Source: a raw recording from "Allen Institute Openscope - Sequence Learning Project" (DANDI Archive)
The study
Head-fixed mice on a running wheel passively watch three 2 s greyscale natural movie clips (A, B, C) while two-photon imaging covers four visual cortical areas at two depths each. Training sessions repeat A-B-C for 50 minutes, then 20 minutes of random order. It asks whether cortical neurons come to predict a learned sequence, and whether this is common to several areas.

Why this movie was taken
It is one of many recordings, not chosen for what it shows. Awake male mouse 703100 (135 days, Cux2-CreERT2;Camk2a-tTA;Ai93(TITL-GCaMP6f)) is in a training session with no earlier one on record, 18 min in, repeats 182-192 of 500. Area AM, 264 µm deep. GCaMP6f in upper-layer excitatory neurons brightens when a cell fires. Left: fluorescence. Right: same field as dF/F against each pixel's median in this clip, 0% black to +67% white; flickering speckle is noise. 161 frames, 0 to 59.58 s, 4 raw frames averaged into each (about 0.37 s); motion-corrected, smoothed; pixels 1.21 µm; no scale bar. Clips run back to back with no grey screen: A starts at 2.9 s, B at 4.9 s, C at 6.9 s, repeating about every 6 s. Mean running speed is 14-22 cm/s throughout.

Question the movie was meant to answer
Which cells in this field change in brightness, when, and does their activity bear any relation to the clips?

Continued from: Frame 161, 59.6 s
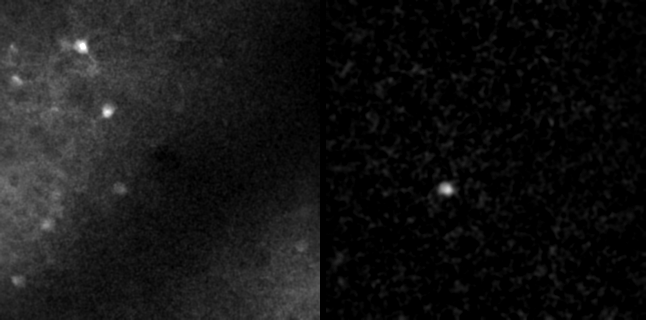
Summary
Sparse excitatory neurons in AM, probably in deep layer 2/3, turn visual, recurrent and state-related input into spikes. Calcium entry brightens GCaMP6f, whose slow decay outlasts firing. Only a few cells were active at once, and membership changed within about a second. The top-edge cell fired midway through B in seven showings (0.0, 6.0, 12.3, 30.2, 35.7, 42.1 and 48.0 s), skipped three (near 18, 24 and 54 s) and also fired in four A showings (3.4, 33.5, 39.5 and 51.4 s) and once in C. The upper pair's lower cell rose, often weakly, in the second half of eight B showings, but not in the last two complete ones. A cell between that pair and the top-edge cell then fired after C's onset in nine of ten showings, missing the one at 42.9 s. Strong bursts also filled dendrites, for example at 4.8, 11.5, 16-17.5 and 44.3-44.7 s, without a fixed phase; backpropagating spikes are the likely carrier. Many other cells fired irregularly.

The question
The movie answers this partly. Individual cells brighten at different times, and several keep a place in the sequence. The strongest link is the early-C cell (1.5, 13.4, 37.6, 49.5 and 55.5 s), usually rising 0.4-0.6 s after C's onset. A faint, blurred cell nearby brightens as B ends in nine of ten B showings. The top-edge cell is less reliable. Sparse, time-precise episodes with variable gain are also how V1 cells answer repeated movies (PMC8397750). Skipped trials may hide spikes, since one or two are mostly missed under population imaging (PMC8060029). Scene drive explains these cells. In a recording of the same field a day later with clips in random order, the early-C cell rose 0.7-0.8 s into two C showings that followed another C, so B need not come first; it missed several other C showings and also brightened once on grey. The pair's lower cell rose weakly late in B whether A, C or grey followed, which weakens the case for anticipation of C. One minute of each cannot exclude prediction; that needs all repeats, the full random block and shuffled controls.

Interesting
1. The upper pair's upper cell stays bright yet never changes here, and the bright cell below barely does, which could suggest poor health. Yet the bright cell fires with its processes at 53.6 s, and the upper cell fires a huge dendrite-filling burst in the next-day recording. Both are alive; I am confident of that, but not of why they are so bright. High GCaMP expression or tonic firing could explain it; a high-resolution stack and targeted electrical recording would tell.

2. The top-edge cell has two firing fields, mid-B and, occasionally, about 0.5 s into A. The two scenes may share a feature, or its gain may vary with state. I am moderately confident; all-repeat averages, scene-swapped clips, and pupil and running regressions would separate these.

3. The cell directly below the top-edge cell fired late in four of the last five A showings and in none of the first five. This could be a growing late-A response, anticipation of B, or chance. In the next-day random block it fired late in some A showings but also during grey screens, so A alone does not explain it. My confidence is low; its trace across all 500 repeats would show whether the change lasts.

